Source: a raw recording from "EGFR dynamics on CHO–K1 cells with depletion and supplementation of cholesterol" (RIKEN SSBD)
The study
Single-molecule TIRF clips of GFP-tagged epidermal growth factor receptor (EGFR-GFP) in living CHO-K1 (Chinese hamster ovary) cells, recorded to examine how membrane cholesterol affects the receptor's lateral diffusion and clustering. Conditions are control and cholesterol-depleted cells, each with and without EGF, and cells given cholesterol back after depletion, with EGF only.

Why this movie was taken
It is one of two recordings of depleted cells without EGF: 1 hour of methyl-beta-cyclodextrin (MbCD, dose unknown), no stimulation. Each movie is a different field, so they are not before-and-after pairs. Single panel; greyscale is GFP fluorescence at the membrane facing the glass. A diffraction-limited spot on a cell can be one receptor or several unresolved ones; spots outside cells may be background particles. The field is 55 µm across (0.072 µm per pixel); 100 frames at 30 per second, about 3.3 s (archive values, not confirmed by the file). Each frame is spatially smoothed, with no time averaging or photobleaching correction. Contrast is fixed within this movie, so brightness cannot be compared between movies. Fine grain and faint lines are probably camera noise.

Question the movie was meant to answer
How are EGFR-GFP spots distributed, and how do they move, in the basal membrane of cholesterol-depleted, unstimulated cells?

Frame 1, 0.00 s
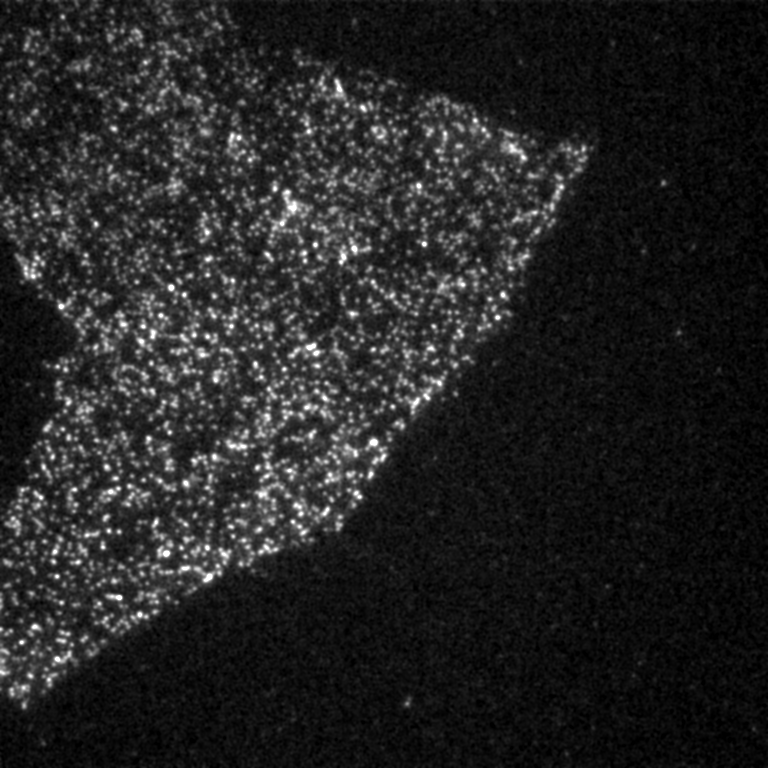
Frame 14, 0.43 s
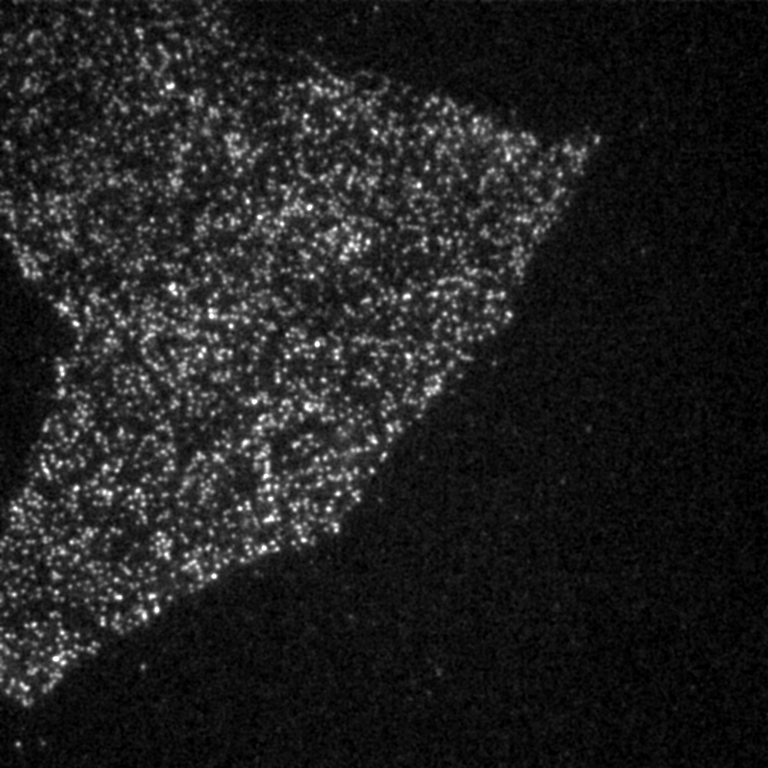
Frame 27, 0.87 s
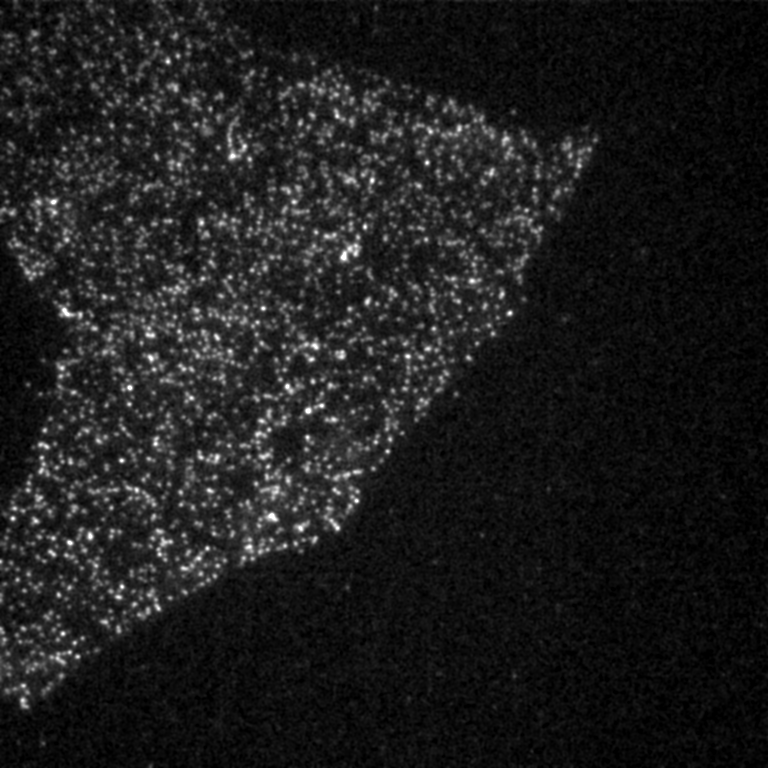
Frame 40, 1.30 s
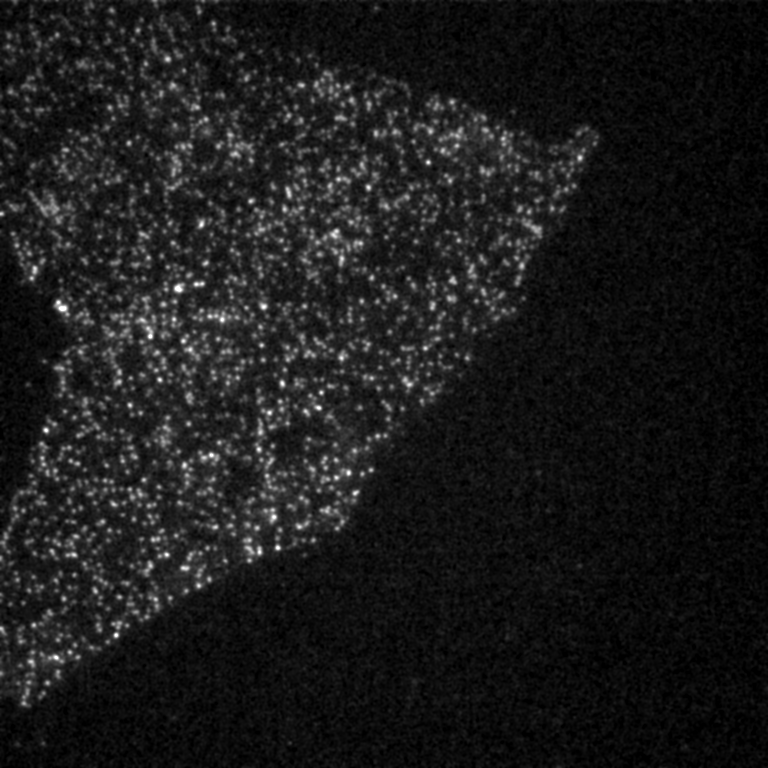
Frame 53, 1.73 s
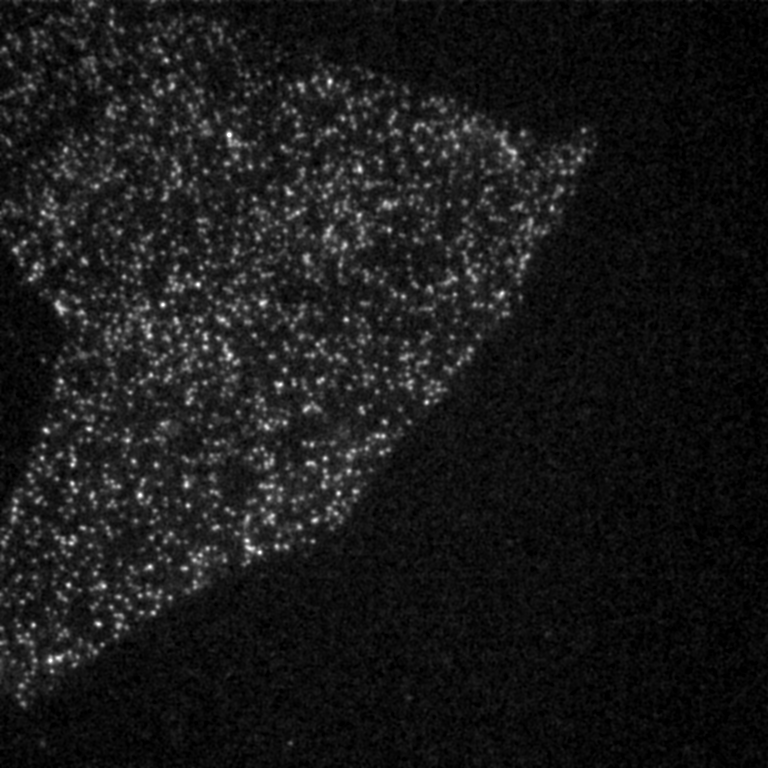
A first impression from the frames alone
The recurrent left-interior site is occupied more often than the notes list, including at the start. Seen: besides the reported episodes, a bright spot lies at nearly the same place (within about 0.5 µm) at 0.00 and 0.17 s, and modest signal is there near 1.6 and 2.60 s. The site is therefore lit in many sampled frames across the whole movie, with dim gaps such as around 1.75 and 2.4 s. Inference: a long-lived structure visited by successive receptors, or a small blinking cluster, fits better than a few independent arrivals. Crowding and choosing the site afterwards still inflate the impression.

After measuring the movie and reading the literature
A busy receptor spot that chance can explain
One spot in one cell's membrane holds bright receptors almost throughout a 3.3-second movie, but in 9 of 11 closely matched simulations freely wandering receptors made a spot at least as bright on average, so no special structure is needed to explain it.

What could not be tested comes first. No clathrin, caveolin, lipid or membrane marker exists here, so no structure can be identified. The statistical test has low power: of 20 simulated traps with threefold enrichment, none reached the real site's joint score and one its time-mean.

What is seen. In one cell, a patch about 1 µm across in the left interior (x≈176, y≈286 px) holds bright EGFR-GFP spots almost throughout 100 frames. The reader's frames check out: lit at 0.00 and 0.17 s, very bright around 1.1-1.5 and 2.7-3.0 s, modest at 1.6 s, weaker near 1.75 and 2.4 s. The gaps are dips: the patch averages about 1.7-3.9 times the cell mean in every frame. Several spots approach, merge and separate, and the brightest wanders by about 0.7 µm, unlike one fixed blinking point.

How unusual it is. The patch is extreme within its cell: second in smoothed time-mean, fourth in bright spots per frame, highest in distinct bright tracks, 13. The reader's refutation test asks whether the best place in simulated diffusion does as well. In 11 simulated fields matched in spot number, contrast, spot size and bleaching, the best site equalled or beat the real one in time-mean in 9, in bright spots in 11, and in tracks in 7. The refutation criterion is met on each of these measures. With no immobile receptors the counts were 3, 6 and 5 of 6. Bright receptors at the site do not take shorter steps than elsewhere.

What speaks against chance. A joint score, occupancy times visitors, was reached in only 2 of 17 matched fields, and 7 of 32 over all nulls. I chose it after seeing the site, so it is weak evidence. The null's autocorrelation is also slightly lower than the movie's. No other movie had as high a joint score (0 of 5), although their areas, densities and lengths differ. By time-mean alone, brighter patches occur in all five others, including controls and EGF-treated cells, so persistent bright patches are not special to depletion.

Could processing make it? Smoothing merges neighbours and clipping hides early brightness, and viewing about 40 frames exaggerates on/off. The persistent brightness itself is present in individual frames.

Literature. The source paper was not found. The nearest paper opened, PMC11548882, reports transient visits of unstimulated EGFR to lipid nanodomains; confinement and coated-pit aggregation are also published. A real domain here would be a further case of a known kind.

Verdict: sound observation; the long-lived structure is not supported (chance with after-the-fact choice, about 65%) and not excluded.

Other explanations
1. Long-lived trap or domain (coated pit, tetraspanin or lipid domain, actin corral) visited by successive receptors, about 20%. FOR: enrichment throughout; 13 tracks; joint score in the upper tail (2 of 17 matched null fields as high). AGAINST: all single measures are reached by chance in most matched fields; no step slowing. Not excluded: of 20 simulated threefold-enriching 0.5 µm traps, 0 reached the site's joint score and only 1 its time-mean, so the test has low power. No clathrin, caveolin or lipid label exists here; it cannot be run.
2. Small blinking or multi-receptor cluster staying put, about 5%. FOR: compact bright spots at frames 37-42 and 83-92. AGAINST: position wanders by about 0.7 µm and several spots are resolved together. No photophysics test is possible with clipped 8-bit data.
3. Membrane topography (closer to the glass, or folded), about 5%. FOR: persistently bright patch. AGAINST: the signal is discrete moving spots. No membrane marker, so untested.
4. Other or camera/display artefact, about 5%; the camera alone is unlikely, since the structure moves between frames.

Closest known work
Nearest: PMC11548882 (opened in passages): EGFR makes transient visits to PI(4,5)P2 nanodomains before EGF, in HeLa; CHO-K1 used for tracking. Same: unstimulated receptor visiting domains. Differs: labelled lipid, super-resolution; no fixed-site occupancy test or cholesterol depletion seen in the passages read.
PMC4648588 (opened in passages): EGFR alternates free, confined and immobile states and aggregates in clathrin-coated pits, mainly after phosphorylation. Differs: MCF-7, about 0.3 particles/µm²; low aggregation in unstimulated cells.
PMC10170156 (opened in passages): unliganded EGFR confined in tetraspanin nanodomains. Differs: identified domains.
PMC4919887 (opened in passages): unliganded EGFR tracks after 1 h MbCD. Differs: quantum dots; no recurrent-site analysis in the passages read.
Left as new: nothing established; only the description of this one patch.

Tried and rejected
First nulls had far too much contrast (SD 1.25-1.40 against 0.69) and were discarded. The second set had more spots (about 2000-2290 per frame) and narrower or differently sized spots than the movie; a better-matched set was then made. Occupancy by any bright pixel saturates near 1 at many sites and discriminates poorly. Counting episodes after gaps gave 1-3 at the site because its signal rarely lapses, so it does not support repeated re-lighting. Exit-barrier traps without preloading gave little enrichment and were not a valid positive control; preloaded traps showed low power. Density correction lowers the site's time-mean to 2.42, fourth in the cell.
Processing: the deposited frames are spatially smoothed and clipped at 255, which merges neighbours and hides early peak brightness; the simulations include smoothing-scale spots and an approximate ceiling. Time-means and occupancy maps are my own averaging, but the spots are also visible in single frames. The reader saw about 40 of 100 frames; I used all 100, and the excerpt exaggerated the on/off impression.

